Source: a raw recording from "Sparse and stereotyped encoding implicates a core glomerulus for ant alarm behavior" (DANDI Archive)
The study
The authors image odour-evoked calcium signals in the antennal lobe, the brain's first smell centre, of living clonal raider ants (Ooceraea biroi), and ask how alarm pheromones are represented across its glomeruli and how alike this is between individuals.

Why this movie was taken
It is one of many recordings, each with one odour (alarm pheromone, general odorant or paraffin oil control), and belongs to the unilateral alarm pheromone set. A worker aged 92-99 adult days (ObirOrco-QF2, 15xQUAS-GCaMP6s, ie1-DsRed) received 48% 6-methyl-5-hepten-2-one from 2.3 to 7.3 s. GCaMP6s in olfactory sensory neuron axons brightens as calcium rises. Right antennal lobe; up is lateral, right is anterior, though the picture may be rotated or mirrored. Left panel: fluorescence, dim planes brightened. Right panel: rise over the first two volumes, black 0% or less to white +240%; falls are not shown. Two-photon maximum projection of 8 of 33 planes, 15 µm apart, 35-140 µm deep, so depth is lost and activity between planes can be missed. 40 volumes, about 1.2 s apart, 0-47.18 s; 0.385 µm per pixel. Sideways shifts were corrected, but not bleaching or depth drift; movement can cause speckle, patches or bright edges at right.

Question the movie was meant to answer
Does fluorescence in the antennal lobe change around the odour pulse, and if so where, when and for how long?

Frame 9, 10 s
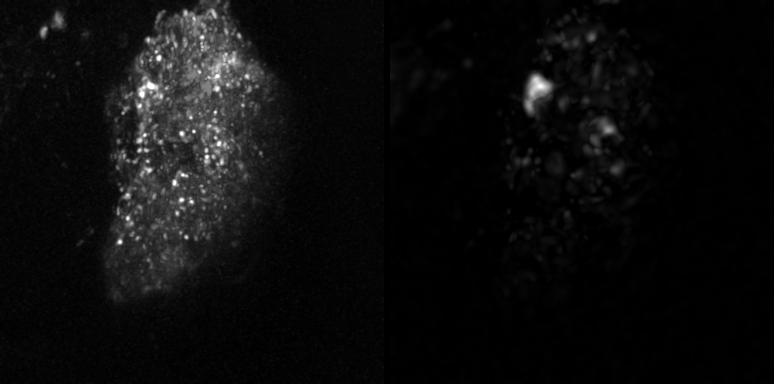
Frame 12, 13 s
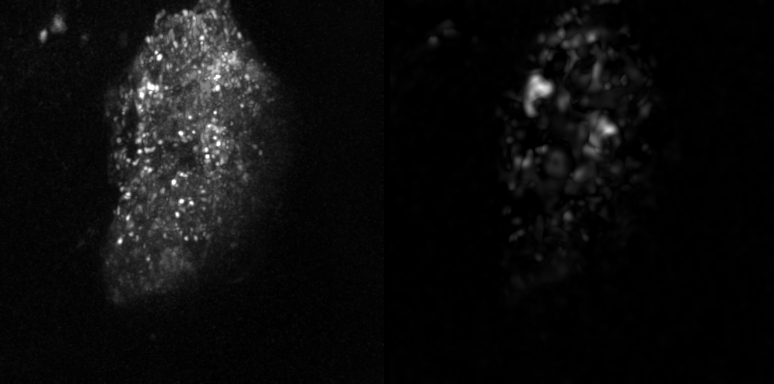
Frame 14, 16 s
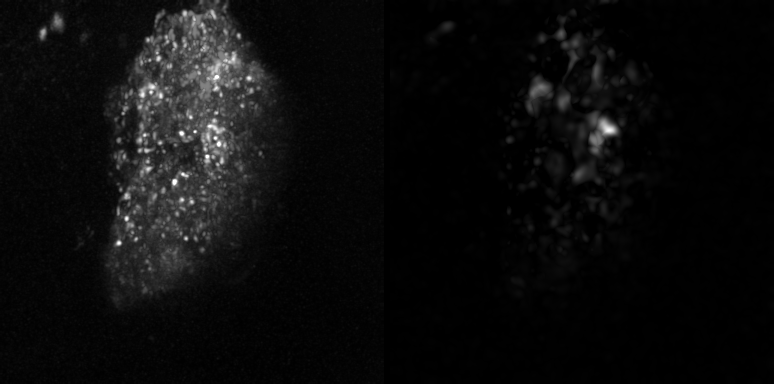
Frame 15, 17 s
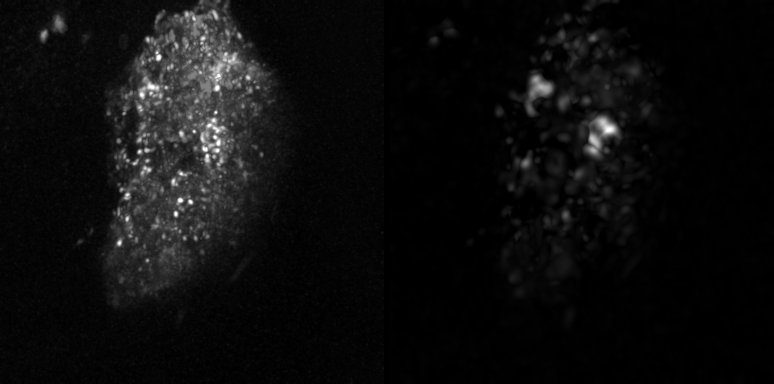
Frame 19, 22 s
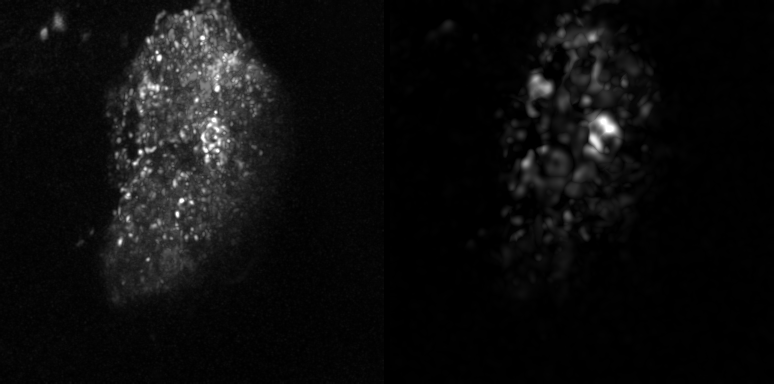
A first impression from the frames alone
Sensory terminals in an anterior-central site brighten after the odour ends, build for over ten seconds and do not decay. Frames: the site is faint up to 8 s, clear at 10 s, the strongest in the lobe by 16 s and close to a plateau until 39 s. It is still a bright compact signal at 41-47 s, when the posterior-lateral site has vanished and the axonal points resemble their early arrangement. A cluster of bright points also gathers there in the raw fluorescence and partly remains at the end. Knowledge: GCaMP6s decay after brief firing is much shorter than this, so the indicator alone does not explain it. Inference: these could be axons with slow or self-sustained firing, an after-odour response, calcium stores or mitochondria that hold calcium, or release from local inhibition at the terminals. Laser-induced calcium loading or a lasting local distortion would also give a plateau without decay.

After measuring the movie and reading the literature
Slow glomerulus response, exaggerated by brain movement
After a five-second puff of one alarm scent, a spot in the ant's smell centre brightened slowly in three recordings from two ants and stayed bright to the end in two of them; this is probably a real slow nerve-ending signal, but brain movement shaped its plateau and sudden drop here, and without a no-scent control the cause is untested.

Three tests this claim needs could not be run: a solvent or no-odour trial, registration in all 33 planes, and a calcium-independent label. One that could be run came out against persistence: the same ant's other trial returned to background by 41-47 s.

The site in the front-centre of the antennal lobe does brighten. It starts at 9.7 s, reaches half its height near 12 s, peaks near 23 s and stays high to 39 s. Plain fluorescence shows it too: allowing an equal search elsewhere in the lobe, its rise ranks first of about 50 windows at 12-20, 20-30 and 41-47 s.

But the axon pattern across the lobe changes over the same period, correlation with baseline falling from 0.97 to 0.45 and returning abruptly to 0.81 at 41 s with almost no sideways shift. The signal follows this with r = 0.93 and halves on return. A maximum projection of widely spaced planes could turn such a depth change into brightening, so the plateau and step are at least partly movement.

Movement is probably not all. Late frames resemble frames 6-8 elsewhere (0.90), yet the site is up to 52% brighter, against 25% for the next highest point, although the local pattern is not fully restored. Of four movies with this odour, three (two ants) show a slow rise at a similar relative place, starting at frames 8-10, each first in rank from 12 to 30 s. One was too unstable to judge. It lasts to the end in two of the three. In the other ant the nearby texture is fairly stable (0.78-0.97 after the first volume), but the signal also correlates with movement (0.72) and creeps up before frame 8. In the same ant's other trial the rise is small (x1.3, or x1.15 at the strict registered position) and opposes the movement index (-0.64).

Nothing requires an OFF response. Glomeruli in other movies also begin near 8.5 s, and the laboratory's methods treat frames 1-5 as baseline and 9-14 as peak. Lingering odour, self-sustained firing, calcium stores and release from inhibition are untested.

The source paper could not be opened. Nearest opened is PMC5960692, where fly sensory axons show prolonged and off calcium responses returning to baseline within 20 s. What remains new is a possible longer tail, in an ant, for this odour.

Judgement: probably a slow, prolonged glomerular signal of a known kind, inflated here by movement.

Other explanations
1. Tissue movement alone brings a brighter structure into a sampled plane, or leaves a lasting local distortion: 25%. For: lobe-wide decorrelation and step return, r = 0.93, 15 um plane gap, the site already bright at the start of the same ant's other trial, local pattern not restored at the end (0.61). Against: residue at matched texture, rec_15993387 with largely stable texture, rec_15992496 anti-correlated with movement.
2. Spontaneous or state-dependent activity not driven by odour: 8%. For: no solvent control, different starting brightness. Against: onset frames 8-10 in three movies.
3. A distinct OFF response or release from inhibition: 5%. Not separable from delivery lag; falls are not shown in the right panel.
4. Laser-induced calcium loading: 2%. Should not start at the same frames in one similar place, nor reverse in the other trial.
Lingering odour, self-sustained firing and calcium stores are untested sub-mechanisms of the favoured explanation.

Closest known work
Nearest: PMC5960692 (opened in passages): Drosophila receptor-neuron axons show on, off and prolonged calcium responses (medians 25, 44, 27%); positive responses in the glomeruli shown reached baseline within the 20 s recording. Same: sensory-axon calcium outlasting odour. What is left as new: only ant, this odour, and a tail of tens of seconds in 2 of 3 testable movies.
PMC11265976 (opened in passages): same species, indicator and laboratory; one response (3-hexanone in PG_b) declines more slowly in old ants. Differs: odour; no tens-of-seconds plateau in what I read.
PMC4994068 (opened in passages): strong pulses give sustained firing in fly sensory neurons after offset, sharpened at terminals by presynaptic GABA receptors; lingering odour left open. Differs: voltage, seconds, fly.
PMC13066794 (not opened; abstract opening in search only): post-odour dynamics in locust antennal lobe and mouse bulb.
PMC13733831 (abstract opened): spontaneous activity in developing ant sensory neurons; not adults after odour.

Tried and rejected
Sideways drift: 0.3 px or less. Bleaching: mean lobe fluorescence falls 67.5 to about 65, and a fall cannot make a local rise. Display effect of the right panel alone: the raw panel shows the same rise. Chance from hand-picking the site: rejected for the 12-30 s rise by equal-search comparison. Baseline choice: frames 1-5 instead of 3-7 give nearly the same values (main x1.39, 1.53, 1.35). Pure movement: favoured first, weakened but not excluded. Same site in the 4-methyl-3-hexanol movie of this ant: registration maps it to y 132, x 228, the active spot is at y 174, x 223, so identity is not claimed. rec_16005300 edge site (r = 0.75 with movement): not counted.
Processing: the maximum projection of 8 planes 15 um apart, already made before I saw it, COULD turn a depth shift into a local rise by letting another plane win; it could produce much of the main plateau and step. It less easily produces the rise in rec_15992496, which opposes the movement index. No averaging over trials; no excerpting in the three movies counted (all 40 volumes), but 47 s hides recovery.

